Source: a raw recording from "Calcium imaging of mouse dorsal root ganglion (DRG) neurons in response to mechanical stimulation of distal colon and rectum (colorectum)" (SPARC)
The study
The authors keep dorsal root ganglia (DRG, T12 to S1) attached to the colorectum ex vivo in warm Krebs solution, apply mechanical and chemical stimuli to the gut, and image the ganglia to map which neurons respond and where they lie.

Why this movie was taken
It is one of many recordings, collected to characterise colorectal sensory neurons across spinal levels. It shows the T12 ganglion of a 19.5-week female from the zymosan group (not explained in the record). VGLUT2 sensory neurons express GCaMP6f (brighter when calcium rises); only a small share of a ganglion's neurons serve the colon. Stimulus, read from the file name: probably graded distension, 15 to 60 mmHg; onset times not recorded. Widefield. Top: fluorescence, reduced in size. Bottom: same field, aligned, each spot's rise over its baseline relative to its surroundings (black none, white 4%), lightly smoothed in space and time; it hides field-wide changes, and focus shifts, movement or debris can light it up. Rings or crescents there are probably dust. 175 frames, 1 in 12 of 2100 kept, so brief events can be missed; about 35 s, timed from this mouse's other recordings. Scale unknown.

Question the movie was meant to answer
Do any neurons in this ganglion change their calcium signal during the recording, and if so, which and when?

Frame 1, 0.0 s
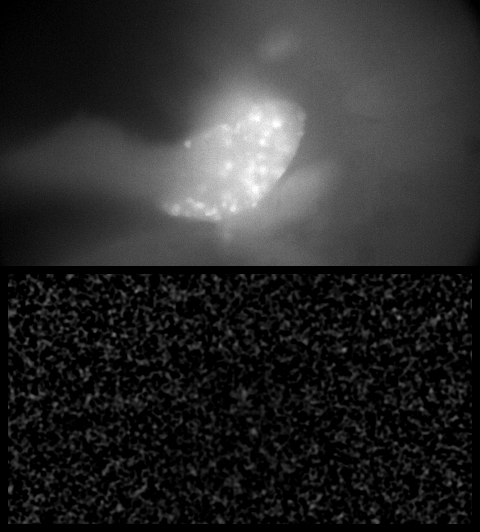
The T12 dorsal root ganglion holds the cell bodies of sensory neurons, each with one axon branch running to the periphery and another to the spinal cord. A small minority reach the colorectum; in mice, splanchnic colonic afferents have their somata in T10 to L1 ganglia [PMC6288476]. When the gut wall stretches, mechanically gated channels in such endings are known to depolarise them. Spikes then travel up the axon and can invade the soma, where voltage-gated calcium channels open and GCaMP6f brightens within a fraction of a second, fading over 1 to 2 s as calcium is cleared [PMC6513768]. If the file name is read correctly, graded distension will test which cells respond; low- and high-threshold afferents should join at different pressures. Zymosan in the gut heightens pain responses to colorectal distension in other work [PMC6288476], but this record does not explain its use here.

For now the ganglion appears to be largely at rest. Dozens of VGLUT2 somata stand out as round bright spots, many crowded along its margins, while a dim band leaving one end is probably nerve or root. This steady brightness reflects indicator level, resting calcium and depth, so the brightest cells are not necessarily firing. The change map shows fine grain, weaker over the ganglion than over its dark surroundings because bright tissue has proportionally less photon noise. One small spot among the mid-ganglion somata may already stand above it, but a single frame cannot establish that.

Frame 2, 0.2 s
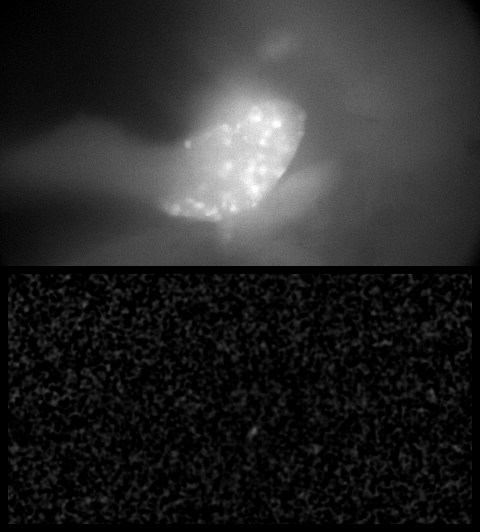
The ganglion still looks essentially at rest, with no sign of a group of afferents being recruited. The VGLUT2 somata keep the same brightness pattern, and the fainter grain in the change map spans tissue and background, so it reflects noise rather than calcium.

One small spot, among the crowded somata in the middle of the ganglion, is the exception: it stands well clear of the grain at about 1% over its baseline, in the same place as the hint in the first frame. It could be one neuron with slightly raised calcium, perhaps from ongoing spontaneous spikes or the tail of firing that began before the recording. A tiny offset of a soma against its brighter neighbours, or slow bleaching from a higher start, would look much the same. Because it was raised from the outset, no onset was recorded and it cannot be tied to distension; a real transient should grow or decay at this fixed position.

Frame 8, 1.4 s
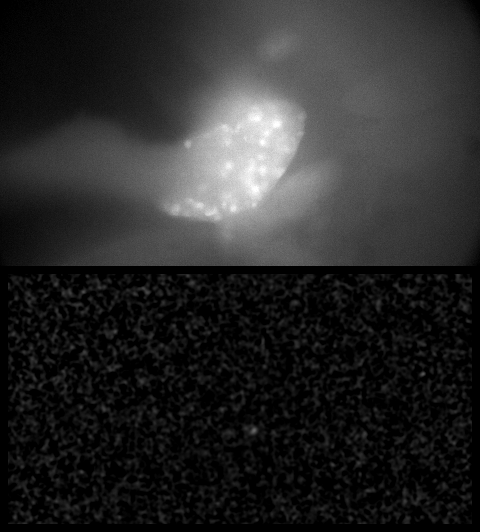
The ganglion is still essentially quiet, and no group of afferents has been recruited. The one candidate neuron, among the crowded somata in the middle of the ganglion, stays raised throughout this second: it dips to about 0.8% over baseline near 1.0 s and is back at about 1.2% by 1.4 s, never falling into the grain. A steady, roughly soma-sized rise at a fixed place makes random grain an unlikely cause. It would fit a cell firing continuously at a low rate, each spike letting in a little calcium before the last has been pumped out, as some sensory neurons do without stimulation. The small dip is no larger than noise and does not mark separate bursts.

The rise remains small, however, and this cell sits beside very bright neighbours, so a constant offset in position or focus, or bleaching, could also hold it there. A still fainter patch over a neighbouring soma is no stronger than the grain and cannot be counted. If distension had begun, this ganglion would show at most one weak candidate, already raised before it, so nothing here can yet be assigned to the gut stimulus.

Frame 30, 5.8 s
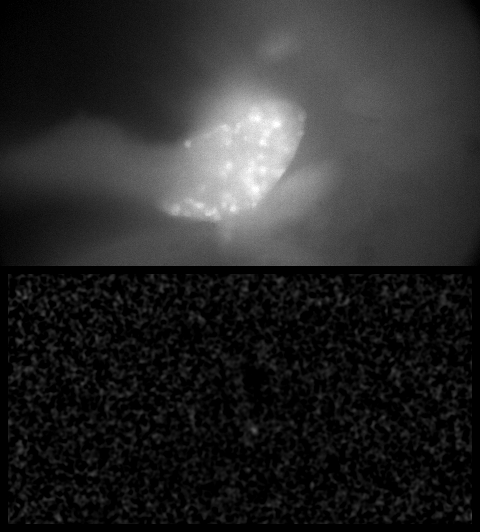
The ganglion stays essentially quiet for these four seconds: no additional neuron clearly rises out of the grain, so no group of afferents is being recruited.

The single candidate neuron among the mid-ganglion somata stays raised without a break, mostly at 1.0 to 1.3% with a shallow dip to about 0.85% near 3.4 s. The level is secure, but the swings around it are no larger than noise, so they cannot be read as separate bursts. In other recordings, GCaMP6f in a DRG soma usually returns to baseline within 1 to 2 s of a spike [PMC6513768], so a plateau this long would need continued low-rate firing or unusually slow clearance. A small lasting offset in focus or position beside its bright neighbours, or slow bleaching, would explain it equally well.

A dark patch in the map now covers bright somata in the upper ganglion, where fluorescence has dipped by about 2%. It spans several cells at once, so it should not be read as inhibition of a neuron.

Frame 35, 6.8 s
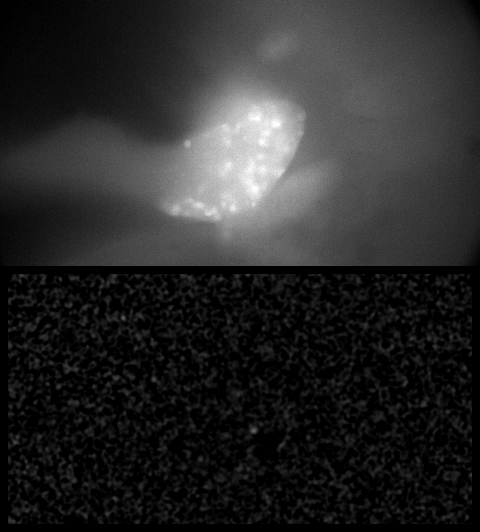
The ganglion still recruits no clear group of afferents, and this second gives a good reason to distrust its small fluctuations. The dark patch that lay over somata in the upper ganglion slid down through the middle by about 6.2 s and now covers somata near the lower part of the margin, beside the candidate neuron. Calcium falling in one cell would stay with that soma, so a patch travelling across many cells within a second is more likely a shadow from something drifting in the bath. The thin arc along the ganglion's margin, appearing as the patch arrives, is probably part of the same disturbance.

The candidate neuron dips by about a third as the patch passes, to roughly 0.8%, and is back above 1.1% by 6.8 s. Its rise is measured against its surroundings, so passing shade could produce this dip and recovery without any change in spiking. It is still raised at the same place, though its cause stays unproven.

The tissue also begins to shift very slightly at about 6 s. Another recording of this ganglion under the same protocol shifts at the same time, so gut distension may be starting to tug on the tethered ganglion.

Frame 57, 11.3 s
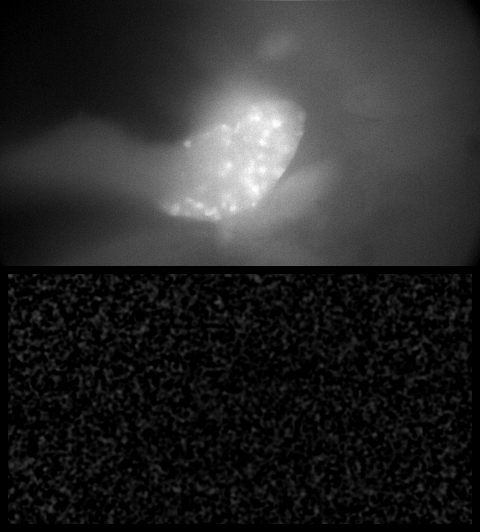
The ganglion loses most of its one steady signal. The mid-ganglion candidate was still raised at about 1% until 8.6 s, after the moving dark patch had gone, so passing shade does not explain it. It then fell from about 0.8% at 9.5 s to 0.3 or 0.5% by 10.9 to 11.3 s. A fall over a second or so would suit calcium being pumped out of a soma after low-rate firing slowed. A small change in position or focus could lower it the same way, and a rise this small cannot separate the two.

A second, fainter spot near the lower margin holds at about 0.5% through most of this period. A soma at the same place was also faintly raised from about 6 to 10 s in another recording of this ganglion, so it may be a real cell, but it is barely stronger than a patch elsewhere that comes and goes with movement.

The slight displacement that began near 6 s is held until about 11 s and then starts to ease. In this laboratory's published protocol each pressure is held for 5 s [PMC6513768], so this may be the first, lowest step. If so, it recruits no clear group of visible cells; brief transients between kept frames could be missed.

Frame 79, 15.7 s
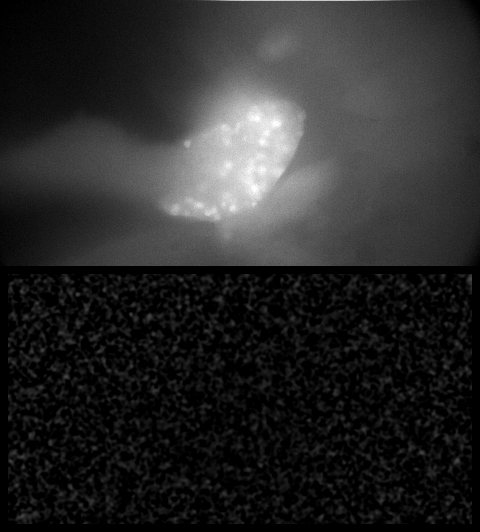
The ganglion recruits no afferents during these four seconds. The mid-ganglion candidate does not recover, but it has not vanished either: it keeps a weak average rise of about 0.4%, seen only when frames are averaged. The fainter spot near the lower margin also lingers at a similar level. Neither steps up with anything, so continued sparse firing is possible but unproven. A faint patch near the isolated soma strengthens around 12.5 s and is gone by about 14.7 s; it comes and goes with small movements of the tissue, so it does not count as firing.

The tissue eases back by about 13 s and then shifts again. The same second shift occurs in another recording of this ganglion under the same protocol, so a second pressure step is a likely cause.

The lack of a stronger response carries some weight. The grain is dimmer over the ganglion than over the darker surroundings, probably because bright tissue has proportionally less photon noise, so a modest sustained rise in a sharply focused soma should show. Sustained firing would keep calcium entering faster than it is cleared, so strong, steady activity is unlikely in these cells. Single spikes, or cells deeper and out of focus, could still escape notice.

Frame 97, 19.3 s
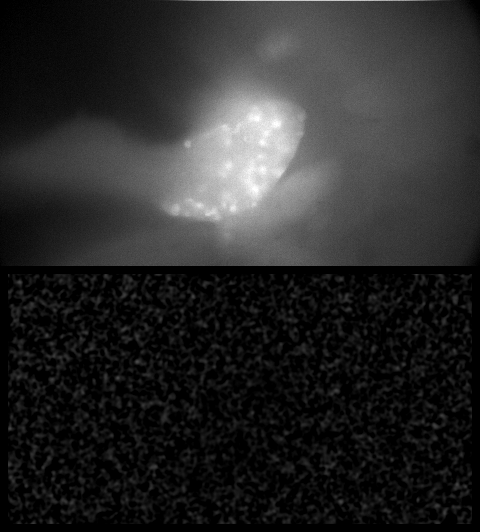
The ganglion recruits no cells for another three and a half seconds. No VGLUT2 soma rises clearly and holds, and most flecks change position from one moment to the next, as noise does and a fixed cell body would not.

The mid-ganglion candidate still averages about 0.4% above baseline, too weak to follow frame by frame. Its slow waning since the start resembles bleaching or slow settling at least as much as a neuron winding down. The lower-margin spot fades over the same period.

The tissue's second displacement is held until about 18 s and then eases, matching the timing in the other recording. If this was a pressure step, silence across the other cells is not surprising: most T12 neurons are known to supply skin, muscle and other organs, so gut stretch should leave them quiet, and there may be few or no colonic afferents in this focal plane. The resting glow of the somata persists, so the indicator is still there to report a strong rise in the cells in focus.

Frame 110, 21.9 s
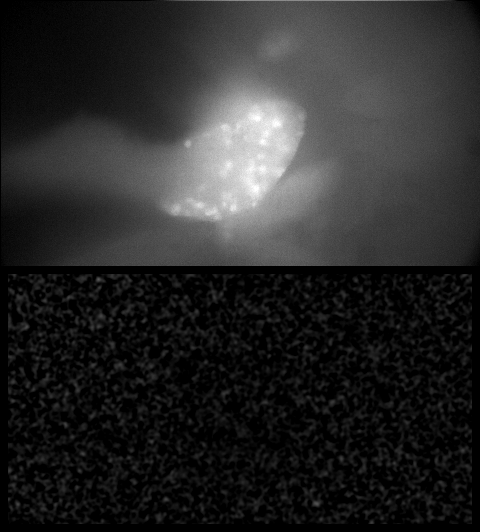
The ganglion recruits no afferents over these two and a half seconds: no VGLUT2 soma holds a calcium rise. The mid-ganglion candidate loses its last weak rise at about 20 to 20.5 s. That coincides with a new displacement of the tissue, so a change in position may explain it as well as an end to sparse firing. Faint curved marks now appear near the upper margin with the shift; they are broader than a soma and are probably dust.

This third displacement begins at about 20 s, at the same time as in another recording of this ganglion, and so probably follows a further pressure step. The kind of silence then matters. Colonic stretch afferents of the pelvic pathway can fire for as long as the gut is held distended, and such a train should keep soma calcium raised across several kept frames. Splanchnic muscular afferents adapt faster, and mesenteric ones, about half of splanchnic mechanosensitive afferents, often adapt rapidly and respond only to noxious distension [PMC6288476]. The visible cells are therefore not strongly and steadily driven, but an afferent firing a few spikes at onset could go unseen.

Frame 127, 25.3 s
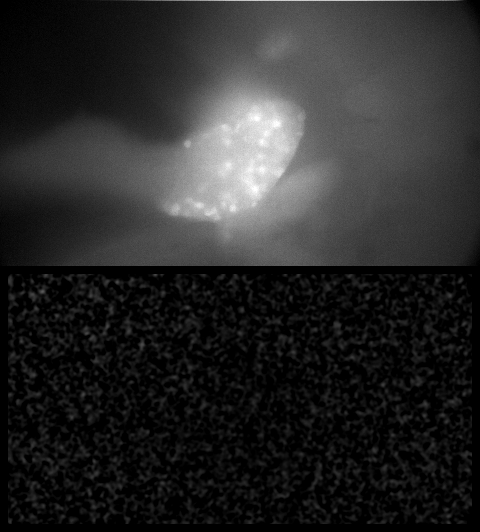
The ganglion recruits no afferents for another three and a half seconds. No VGLUT2 soma holds a local calcium rise, the mid-ganglion candidate does not return, and the strongest flecks change place from one moment to the next, as noise does. The tissue stays displaced until about 24.5 s and then swings back, and the faint curved marks near the upper margin disappear with it. A hold of about 5 s fits a pressure step better than a drifting bath, yet neither the hold nor the release is followed by a visible response.

This also bears on spontaneous firing. Most sensory somata are known to sit quietly near a negative resting potential, held there largely by potassium conductances, and spike only when their endings are driven. In other work, inflammation can make some of them more excitable and even active without a stimulus. The cells in focus show no strong sustained activity of that kind, although this animal belongs to the zymosan group. That does not argue against sensitisation, which may only lower the threshold to stretch, and sparse single spikes could still be missed.

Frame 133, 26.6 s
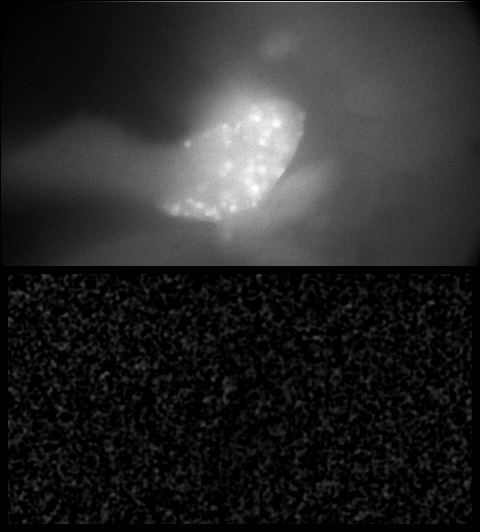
The ganglion stays at rest through most of this second, and no VGLUT2 soma holds a calcium rise. At 26.6 s, a faint curved patch appears about where a bright soma sits on the upper margin of the ganglion. It was absent in the frames just before but resembles the marks present during the previous displacement, so it does not count as firing.

The whole field also shifts by 26.4 to 26.6 s, the fourth such displacement and the most abrupt. Since the ganglion is still tethered to the colorectum, stretching the gut could tug on it. The fourth shift begins at the same moment in another recording of this ganglion, and the published protocol uses four pressures of 15, 30, 45 and 60 mmHg [PMC6513768], so this is probably the onset of the highest step rather than random bath flow. A displaced dust shadow or bright soma would light one side as a crescent, which fits this patch better than calcium entry. A real response should fill out into a round soma-sized rise and persist or decay there.

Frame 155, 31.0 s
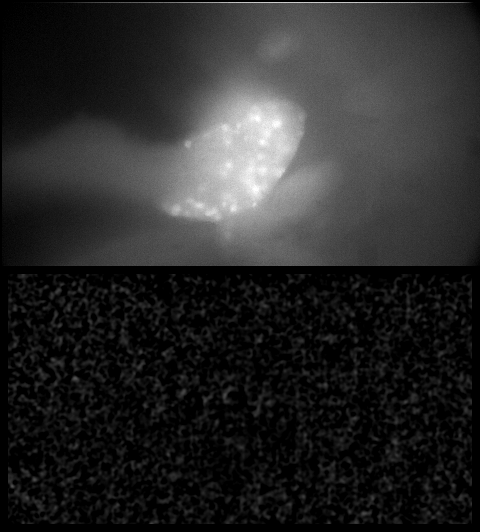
The ganglion recruits no afferents for these four seconds. The soma on the upper margin does not develop a calcium response: the faint mark there persists at about the same place from 26.6 to 31.0 s, but it stays a hollow crescent and never fills in. Calcium entering through a spiking soma's membrane diffuses through its cytoplasm within a fraction of a second, so firing should light the whole cell body and then fade, not hold a rim for over four seconds.

Other arcs strengthen with it, including one at about 29.6 s near the isolated soma but not centred on it, and others outside the ganglion. The main crescent belongs to a ring larger than a soma. Fixed dust revealed by alignment is therefore the likeliest cause.

The tissue is held displaced throughout, about as long as one 5 s pressure step. The same plateau and arcs appear at the same time in another recording of this ganglion, so the gut is probably at its highest pressure now. No visible soma follows with firing, which makes strong, maintained drive of the cells in focus unlikely at this step.

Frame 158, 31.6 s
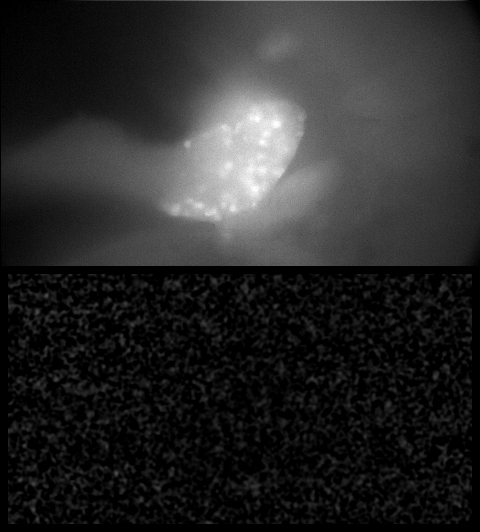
The ganglion remains without a calcium response, and the mark on its upper margin now shows itself to be something other than a firing neuron. The crescent, still present at 31.0 s, fades at 31.2 s and is lost in the grain by 31.4 to 31.6 s, just as the edges of the field move back from their earlier displacement. Calcium in a large sensory soma is buffered and pumped out gradually, so a signal held for over four seconds would be expected to decline more slowly than this. Loss in step with the shift supports the reading of fixed dust exposed by alignment.

The return ends a displacement held for just under 5 s, and another recording of this ganglion returns at about the same time. Release of the last pressure step is therefore the likeliest cause, though no pressure trace confirms it. No VGLUT2 soma rises as the gut presumably relaxes, and the mid-ganglion candidate stays silent, so neither the hold nor the release has a visible neural counterpart in the cells in focus.

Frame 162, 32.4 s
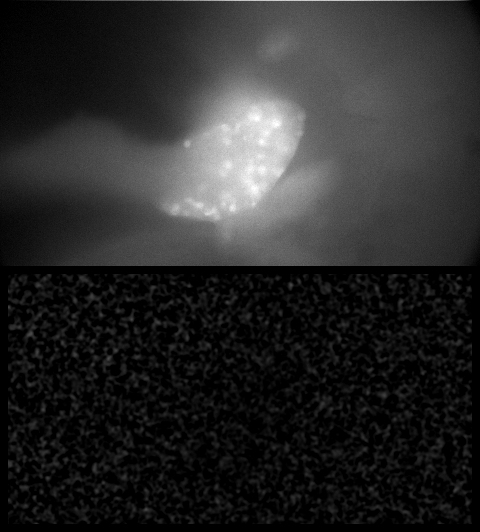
The ganglion stays at rest for this further 0.8 s: no VGLUT2 soma holds a local calcium rise, the mid-ganglion candidate remains lost, and the upper-margin crescent does not clearly return now that the tissue is moving back, which suits the earlier dust reading.

The wait since the movement at about 31.2 s is informative. Even unmyelinated colonic afferents, known to conduct at roughly half a metre per second or faster, should carry spikes over the few centimetres from gut to ganglion in about a tenth of a second, and GCaMP6f should brighten soon after. If release of pressure strongly drove afferents in focus, their somata should probably have shown it by now, so conduction delay is a poor explanation for the silence. The visible cells may supply other organs, may be colonic afferents insensitive to this stretch, or may have fired too few spikes to detect.

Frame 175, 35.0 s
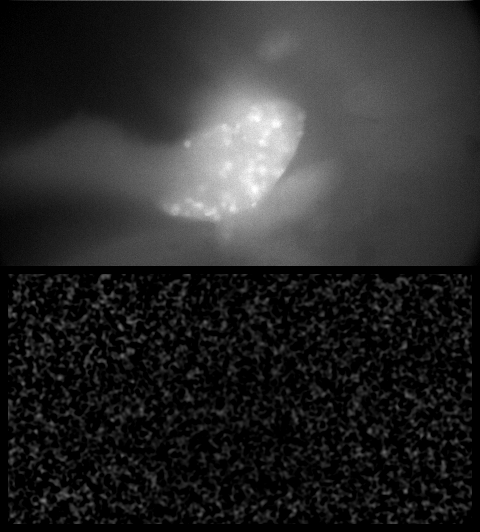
The ganglion ends the recording at rest: no VGLUT2 soma holds a clear local calcium rise over these last two and a half seconds, and the mid-ganglion candidate shows no more than a doubtful trace in the last half second. The stronger grain at 35.0 s covers dim surroundings and tissue alike. It is probably less smoothing in time at the movie's end, not many cells firing at once. By contrast, in another recording of this ganglion a soma near the lower margin brightens by 4 to 5% after about 32.5 s; here a faint spot at its place stayed near 0.5% until about 16 s and shows nothing now.

Over the whole recording, no neuron gives a convincing response. The best candidate was steadily raised by about 1.1% until 9 s, weakly raised until about 20 s, then silent; sparse firing, slight movement or bleaching could explain it. Four displacements of the tissue, each held for about 5 s, probably mark the four pressure steps. The in-focus cells were not strongly and persistently driven by any of them, perhaps because most T12 neurons serve other tissues. Their silence cannot be read as an effect of zymosan, and brief transients or deeper cells may have been missed.

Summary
The T12 ganglion houses sensory cell bodies whose peripheral axons reach skin, muscle and viscera; only a few supply the colorectum. Stretch is known to open mechanically gated channels in colonic endings. Spikes invading the soma then admit calcium, which brightens GCaMP6f until it is buffered and pumped out.

Here no group of afferents was recruited in 35 s, and dozens of VGLUT2 somata kept their steady glow. One mid-ganglion candidate neuron was raised from the first frame, steadily at about 1.1% until 9 s. It fell to about 0.4% by 11 s and was lost by about 20.5 s. A fainter spot near the lower margin held near 0.5% from about 6 to 16 s. A dark patch crossed many somata from 5.8 to 6.8 s, too widely for one cell's calcium, and was probably a passing shadow.

The tissue shifted slightly four times, at about 6 to 11, 13 to 18, 20 to 24.5 and 26.3 to 31.2 s. Another recording of this ganglion, also probably graded distension, shows the same four shifts at the same times, and the shear recording does not. The published protocol uses four pressures of 5 s each [PMC6513768], so these shifts probably mark the pressure steps. Hollow crescents came and went with the larger shifts, so they were probably dust exposed by alignment.

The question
No neuron shows a convincing calcium response. The mid-ganglion cell is the best candidate: its rise is well above the grain, but it was present before any step, has no recorded onset and declines without following the steps. Sparse firing, a slight offset or bleaching could each explain it. The lower-margin spot is weaker still. Apart from the candidate, nothing in the ganglion exceeded about 1% over 0.6 s, whereas single spikes usually gave more than 3% in earlier work with this method [PMC6513768]. The crescents should not be counted as neurons.

Strong, sustained firing in focused cells is therefore unlikely at any of the presumed pressures. Brief transients, deeper cells and field-wide changes remain untested, and the timing of pressure is inferred from movement, not recorded.

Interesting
First, the candidate's early plateau could be low-rate spontaneous firing that waned, perhaps as the cell settled after handling or light onset. Confidence is low: the same place shows no such plateau in two other recordings of this ganglion. Its trace from all 2100 frames, compared with its neighbours and a motion trace, would test this; repeats with tetrodotoxin would show whether spikes are needed.

Second, a soma near the lower margin brightened by 4 to 5% in the other distension recording, after the fourth shift ended, and was faintly raised there from about 6 to 10 s. The faint spot here lies at its place. It may be a real, variably active neuron; repeated distensions at one focal depth would show whether it follows pressure or fires on its own.

Third, the gut's stretch probably reached the ganglion as a mechanical tug without visible spikes. Splanchnic afferents are often high-threshold or rapidly adapting [PMC6288476], so a few onset spikes could hide between kept frames. A pressure trace with the full-rate movie would test this, and a high-potassium challenge would show which cells can report calcium.

